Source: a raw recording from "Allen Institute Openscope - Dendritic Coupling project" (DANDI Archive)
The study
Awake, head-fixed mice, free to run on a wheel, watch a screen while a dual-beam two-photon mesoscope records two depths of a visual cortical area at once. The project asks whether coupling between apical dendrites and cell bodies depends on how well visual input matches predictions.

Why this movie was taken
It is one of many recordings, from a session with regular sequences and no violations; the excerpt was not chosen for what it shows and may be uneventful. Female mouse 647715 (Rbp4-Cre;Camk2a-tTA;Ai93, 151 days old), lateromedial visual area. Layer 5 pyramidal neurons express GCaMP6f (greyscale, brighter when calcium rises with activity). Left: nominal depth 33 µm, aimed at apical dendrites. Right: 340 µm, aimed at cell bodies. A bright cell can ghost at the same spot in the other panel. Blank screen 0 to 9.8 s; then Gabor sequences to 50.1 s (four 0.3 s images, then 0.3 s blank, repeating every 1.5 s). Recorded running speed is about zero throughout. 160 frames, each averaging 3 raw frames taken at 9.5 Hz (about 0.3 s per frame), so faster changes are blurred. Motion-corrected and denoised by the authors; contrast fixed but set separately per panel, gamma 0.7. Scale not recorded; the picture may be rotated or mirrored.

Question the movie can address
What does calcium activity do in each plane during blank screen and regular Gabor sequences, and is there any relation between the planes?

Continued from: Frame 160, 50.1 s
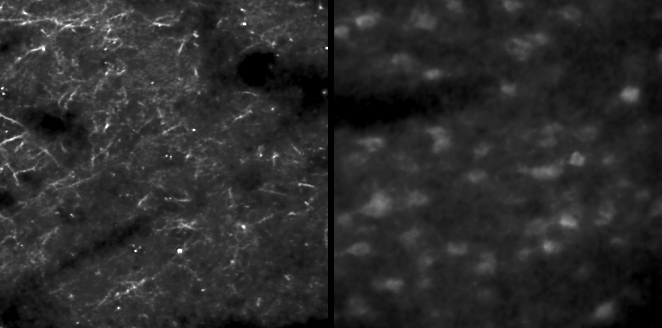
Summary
Layer 5 pyramidal neurons combine deep, perisomatic input with input to an apical tuft near the surface. GCaMP6f shows calcium rising in either compartment. On the blank screen a few somata fired briefly (2.2 s, 5.4 s), with no branch-wide tuft event seen. During the Gabors, somata fired in a staggered way: two burst at 12.3 s, others followed by 12.9 s, and a compact cell peaked around 16.4 s. Its neighbour across the group stayed raised from 31.5 to beyond 35 s, probably through repeated bursts. The overlapping vessel-side pair proved to be separable cells at 43.8 s.

Tufts were mostly quiet, with events lasting a second or less at 11.7, 13.6, 15.4, 18.3, 19.5, 22.1, 27.1, 33.4, 35.6, 42.6 and 43.2 s. The widest filled forks, hook and side branches at 45.7 s and cleared by 46.7 s. Back-propagated bursts or dendritic spikes could drive these. By 50.1 s most cells were near their starting brightness, so steady differences probably reflect indicator level or resting calcium.

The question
The movie answers this partly. Large events are sparse and differ from one sequence to the next, yet a weak response is locked to the sequences. Diffuse neuropil in both planes rises through roughly the first 0.6 s of a sequence and falls through the last images and the blank, in 22 of 27 sequences for the deep plane. Neuropil is also more reliable than somata in V1 layer 2/3 (PMC5519560). At least two somata keep a fixed place in the sequence. One short blank that always comes first cannot measure how much activity the Gabors add.

The relation between planes is suggestive but unproven. Two sets of branches repeatedly brighten with a particular soma, while most somatic bursts lack a tuft event. That is expected in part: in V1 layer 5 neurons at least 40% of somatic transients weaken before the distal tuft, while almost all tuft events appear at the soma too (PMC6974354). Parents or tufts may also lie outside the planes. Without violations, prediction cannot be tested.

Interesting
First, the vessel-side neuron fired in 11 of 27 sequences, odd and even, and always peaked 0.5 to 1.0 s after onset. The compact soma beside the elongated cell began its clearest rises at 0.6 to 0.7 s. Unreliable visual drive is likely, with fairly high confidence. Many more sequences and shuffled image order would show which Gabor matters.

Second, much of the tuft active at 45.7 s also fired, more weakly, at 19.5 s, and one soma near the compact cell rose both times in the same proportion. One neuron is plausible, with moderate confidence, because it is one match among many possible pairs and they lie about two-thirds of the field apart. A traced dendrite would settle it.

Third, the diagonal branches (35.6, 40.3, 43.2 s) and a segment near the vessel (35.9, 40.3, 46.3 s) brighten with the edge soma. They do not always fire together, so shared input early in the sequence competes with one cell. Sparse labelling and a somatic recording would separate them.

